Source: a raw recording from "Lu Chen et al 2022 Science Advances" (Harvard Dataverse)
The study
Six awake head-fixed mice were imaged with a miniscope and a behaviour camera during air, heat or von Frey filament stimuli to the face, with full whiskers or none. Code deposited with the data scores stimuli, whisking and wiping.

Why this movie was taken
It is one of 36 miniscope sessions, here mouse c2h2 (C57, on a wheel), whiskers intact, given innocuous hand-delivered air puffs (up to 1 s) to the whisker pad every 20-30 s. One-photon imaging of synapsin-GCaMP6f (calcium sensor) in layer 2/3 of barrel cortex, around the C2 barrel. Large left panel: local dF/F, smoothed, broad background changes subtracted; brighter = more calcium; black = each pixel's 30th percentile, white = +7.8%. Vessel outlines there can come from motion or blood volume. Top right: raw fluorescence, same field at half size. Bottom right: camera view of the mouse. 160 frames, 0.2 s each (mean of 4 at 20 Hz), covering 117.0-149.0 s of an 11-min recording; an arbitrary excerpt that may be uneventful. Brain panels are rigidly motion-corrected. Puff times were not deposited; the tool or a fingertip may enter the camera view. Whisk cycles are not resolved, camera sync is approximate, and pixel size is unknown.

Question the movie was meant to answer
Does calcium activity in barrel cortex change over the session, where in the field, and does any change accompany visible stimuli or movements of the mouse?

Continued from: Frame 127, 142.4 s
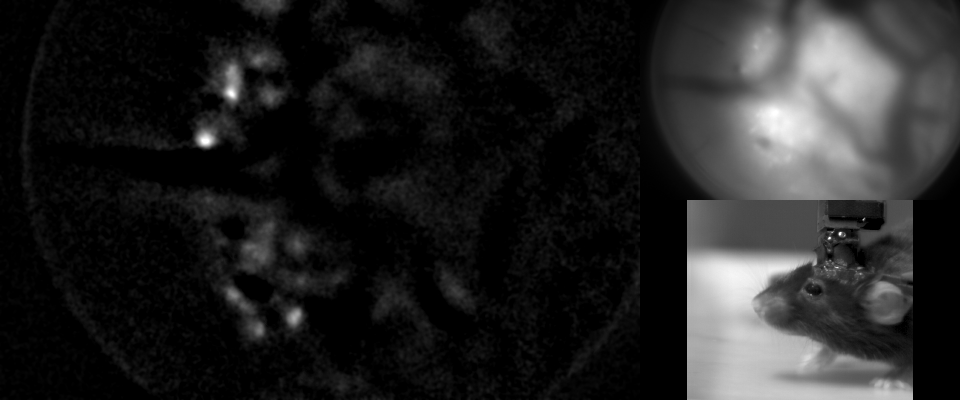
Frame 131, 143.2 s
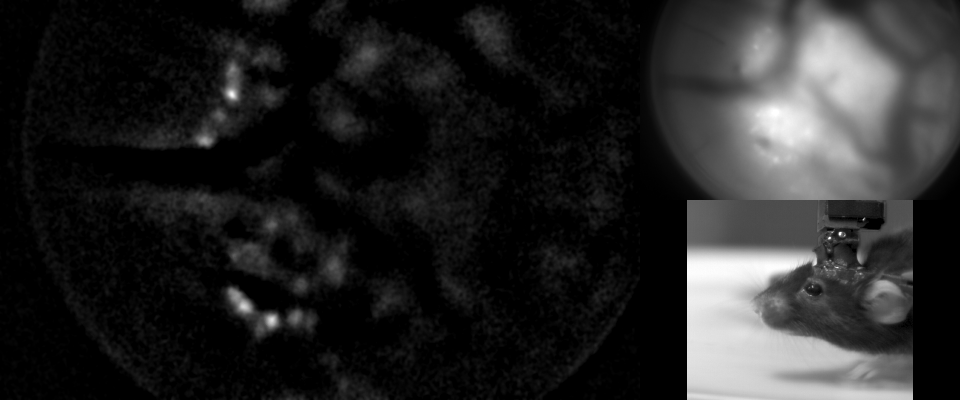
Activity in barrel cortex reaches its broadest extent after the probable puff, then passes from the upper group back toward the lower edge of the cluster. The lit area is about 3.6% of the view at 142.6–143.0 s, matching the maximum after the first puff and roughly three times its level just before this one. The experimenter's blurred hand appears and leaves by 143.0 s without a new facial reaction.

The neuron beside the horizontal vessel dims steadily, as falling spiking and calcium clearance would produce; the upper neuron fades more slowly. In the lower cluster, two cells that began rising before 142.6 s are bright by 142.8 s, and a neighbour is bright by 143.2 s, while the small spot that had just appeared weakens. The mouse keeps running with its eye open and whiskers fanned, but the wheel is turning no faster than before the puff. A delayed puff response, whisking or arousal thus explains the broadening better than a run onset.

The horizontal vessel is darkest relative to the tissue by 143.2 s, as it was about 1.5 s after the first reaction, without measurable widening in the raw view. Blood absorbs light and surface vessels can mask cortical fluorescence (PMC12119086), so blood volume is plausible, but a focus change remains possible, also for the diffuse patches.

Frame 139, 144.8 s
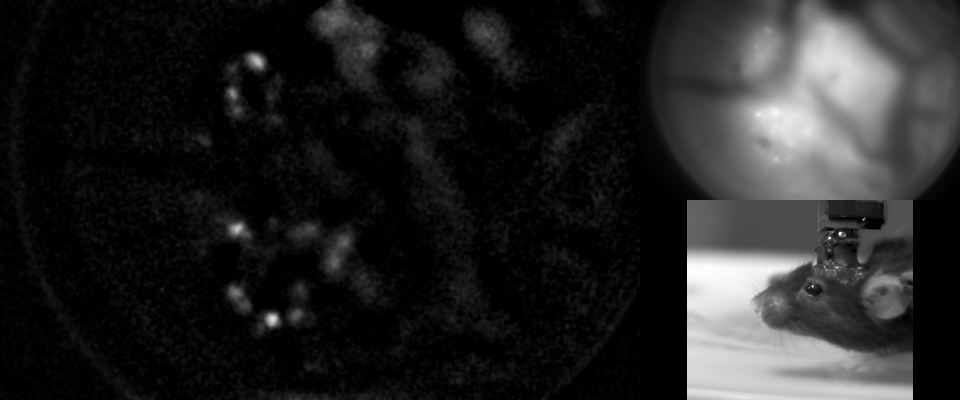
Barrel cortex recruits two more neurons while the mouse keeps running, about 2.5 s after the probable puff, as the broad response subsides. One at the top of the lower cluster appears from about 143.4 s, peaks around 144.0–144.2 s and then eases. It occupies the same place as the neuron that led before the first puff and again near 128.7 s, so it probably fires in recurring bouts. One in the upper group, the compact neuron of 132–136 s, appears by 143.8 s, rises to 144.2 s and then holds, so it probably keeps spiking. The neuron beside the horizontal vessel nearly disappears, as expected from calcium clearance, and the lower-edge leader persists while dimming. Both new rises are too late for a direct sensory volley. The wheel mark passes again at 143.4–144.0 s, the eye is open and the ear rotates by 144.8 s, so locomotion, whisking or arousal are likelier drivers, though spontaneous turnover remains possible.

The vessel's dark outline fades over about 0.8 s from 143.2 s as its bright flanks dim. That gradual course does not separate a relaxing blood-volume change from brain settling or a focus change. The same shift may have helped reveal the new cells, but it cannot easily explain signals that persist beyond it.

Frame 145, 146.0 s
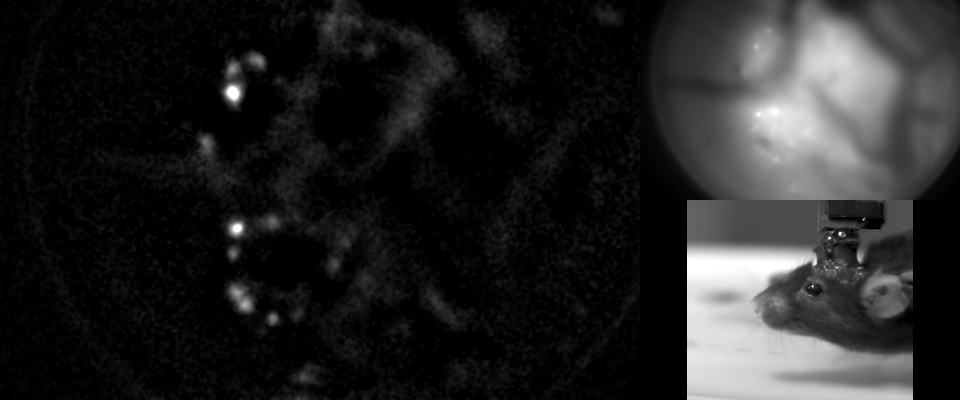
Several neurons in barrel cortex now rise almost together, a closer approach to shared recruitment than most handovers outside the post-puff periods, though still selective. At 145.2–145.4 s the cell at the top of the lower cluster, which had been easing, brightens again. A small neighbour below it, a pair near the lower edge and a source beyond the cluster strengthen too, and the neuron beside the horizontal vessel that led after the puff reappears. In the upper group, the neuron that emerged first after the puff, and had been fading since 142.6 s, rebounds to saturation by 145.6 s and holds, so it probably fires a new burst. The uppermost cell and the former lower-edge leader dim, consistent with less spiking and calcium clearance.

No tool is near the mouse and its eye stays open, so a puff is unlikely. The mouse is still running and the whiskers look fanned, so whisking, running or arousal could be a common input. Some post-puff cells can thus become active together again without a new stimulus.

The rim outline switches sides meanwhile and diffuse patches rearrange, so brain motion or focus change may exaggerate this synchrony, but it poorly explains the saturated cell.

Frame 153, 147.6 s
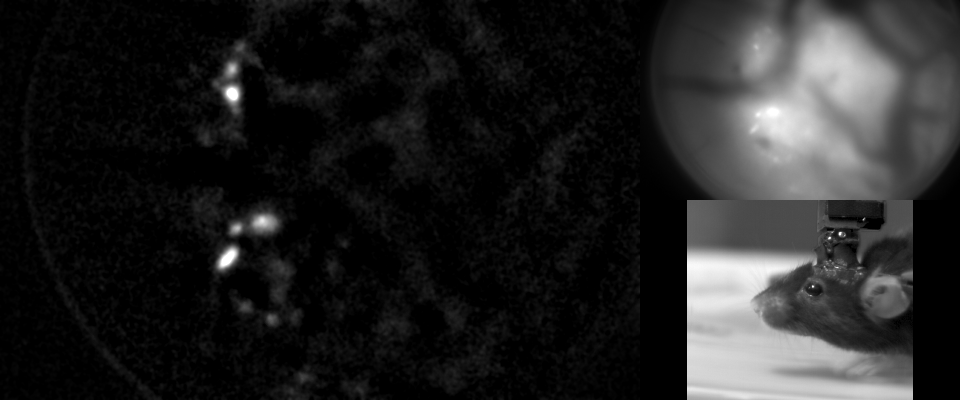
The near-simultaneous group in barrel cortex breaks apart, and individual neurons again take separate turns. The lower-edge pair and the source beside the horizontal vessel fade by about 147.0 s, while the cell at the top of the lower cluster dims gradually, consistent with less spiking and calcium clearance. Its broader neighbour climbs from 146.4 s and peaks at about 147.2 s. A second upper cell, just above the saturated one, brightens by 146.8 s. An elongated source below them is faint at 147.2 s, clear by 147.4 s and near saturation at 147.6 s, when it also stands out in the raw view. This steep rise suggests a burst; its outline and position match those of the neuron active after the first puff. The upper saturated cell persists, so it probably keeps firing.

The mouse keeps running, with its eye open and no tool visible, so running or whisking could contribute, but the divergent timing argues against one shared drive and weakens my synchrony reading.

The horizontal vessel darkens by 147.4 s as diffuse streaks fade, so motion, focus or blood volume may contribute to those changes.

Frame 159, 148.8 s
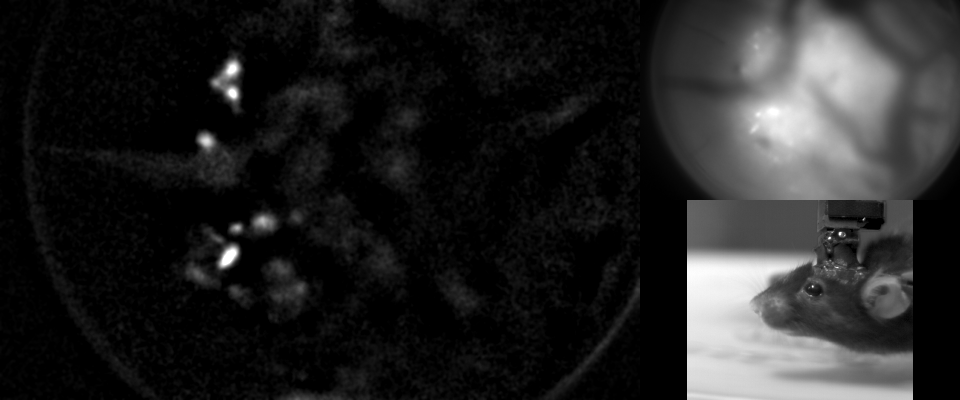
Barrel cortex sustains one strong burst while another neuron joins. The elongated source stays saturated from 147.8 s, longer than a single GCaMP6f transient would, so it probably keeps firing. Its small neighbour peaks near 148.0 s and dims, and the broader cell declines slowly, consistent with less spiking and calcium clearance. A thin process-like signal beside the elongated source strengthens to about 148.2 s, then weakens; it could be a dendrite or a partly overlapping cell.

The compact neuron beside the horizontal vessel climbs again from 148.4 s, and the uppermost cell of the active pair strengthens as the one below it eases slightly. The vessel band, rim outline and diffuse patches brighten simultaneously, so brain motion or focus change may contribute, though the compact cell stands out from the band.

The mouse keeps running with its eye open and no tool visible, so running or whisking remains possible. Across this excerpt, activity turns over continually in a few neurons. The lit area was widest within about 1–2.5 s after each of the two probable puffs, but broad background changes are subtracted from this signal, so it cannot exclude a wider response.

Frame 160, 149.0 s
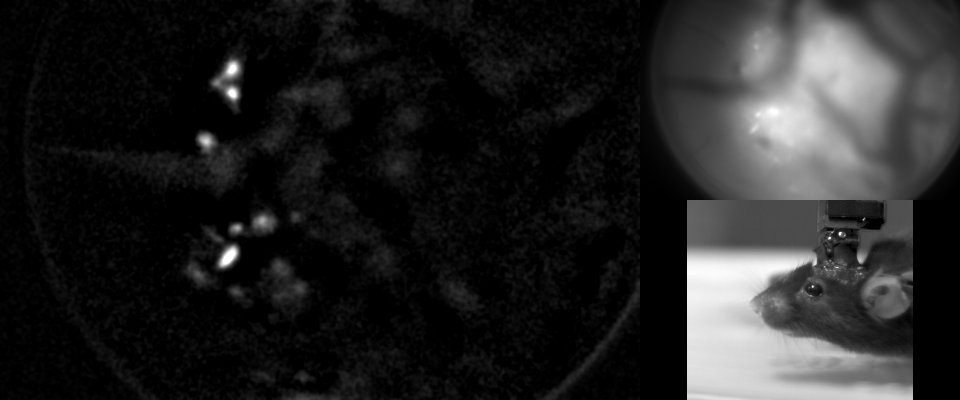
The active ensemble in barrel cortex barely changes over this last 0.2 s. The elongated source stays at the top of the scale and the two upper cells hold their signal, so these neurons probably keep firing or still carry calcium from very recent spikes. The compact neuron beside the horizontal vessel is slightly dimmer, which would fit the end of a brief burst, but one frame cannot separate that from flicker. The rim outline and some diffuse patches weaken while the bright cells keep their places, again favouring a small brain or focus shift for the diffuse part.

The mouse keeps its eye open with no tool nearby. Its whiskers stand out more clearly around the snout and below the chin, which could reflect a changed whisker position or less motion blur. Whisking therefore remains a possible input, but the cortical signal shows no matching change here.

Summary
Whisker deflection drives trigeminal afferents, then brainstem, thalamus and layer 4, which excite layer 2/3 neurons along with motor and arousal inputs. Spikes admit calcium, which GCaMP6f reports with a lag of several hundred milliseconds. Throughout, the mouse ran, with a wheel mark returning about every 2.4–3.5 s away from the puffs, and a few neurons were active at once in changing combinations. Activity was already turning over before any stimulus (117.0–120.6 s). A probable puff closed or hid the eye at about 121.6 s; compact signal dipped, upper-group cells appeared from 121.8 s, an elongated source climbed at 122.2–122.6 s, and activity broadened until 123.8 s. Staggered handovers followed without a stimulus, including new bursts near 125.5 and 133.1 s, a blink without a tool (126.7–126.9 s) and a quieter spell from 136.3 s. A second probable puff came at 141.2–141.6 s, followed by upper-group neurons at 141.8–142.4 s, the broadest activity at 142.6–143.0 s, then lower-edge cells. Several neurons rose nearly together at 145.2–145.4 s without a puff, then diverged. By 149.0 s the elongated source and two upper cells remained strongly active.

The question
Partly. Activity clearly changes within these 32 s, but the excerpt cannot show a trend across the 11-min session. Compact signals concentrate in an upper group and a lower cluster on either side of the horizontal vessel. Both probable puffs were followed by a broader lit area: 3.6% of the view at 123.8 and at 142.6–143.0 s, against a median of 1.7%, the largest values in the excerpt. The upper-group pattern after the second puff resembled that after the first more than any other earlier time (correlation up to 0.74; median 0.05). A puff-related response there is therefore likely, though compact activity rose clearly above its usual range only after the second puff. Two other mice (c2h1, c2h3) also showed a larger lit area after comparable tool approaches. Sensory input, whisking and arousal cannot be separated. The local signal subtracts broad changes, so it cannot exclude a field-wide response; the raw view brightened after both puffs but equally at 130.3–132.5 s without one. The mouse kept running through active and quiet spells; in other work running raises layer 2/3 activity (PMC6565743), but here running alone did not set the level. Whisking could not be resolved.

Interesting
1. The upper group lit up in a similar pattern after both reactions (122.0–123.0 and 141.8–142.9 s), while the lower cluster responded differently. This could mean a small, reproducible puff-responsive group, recruited directly or through whisking or arousal. Confidence is moderate with two events; many timed puffs, sham approaches and fast whisker tracking would test it.

2. Some neurons fired in recurring bouts. One at the top of the lower cluster led near 118–121, 128–130 and 144–147 s, and the elongated source was active at 122.6 and 147.6 s with the same outline. The signal there at 133.1 s came from a rounder, slightly displaced source, probably a second overlapping neuron, which also contributed near 125.5 s. Repeated bursting is moderately likely; two-photon imaging with targeted electrical recording, plus comparison with running speed, would test it.

3. The horizontal vessel was darkest against the tissue at 123.0 and 143.2 s, about 1.5–2 s after each facial reaction, without measurable widening, and recovered over about 1–2 s. Blood volume could explain this, since blood masks fluorescence (PMC12119086), but image sharpness changed too, so focus or brain displacement is not excluded. A calcium-independent reference channel with vessel-diameter and axial-motion measurements would separate them.

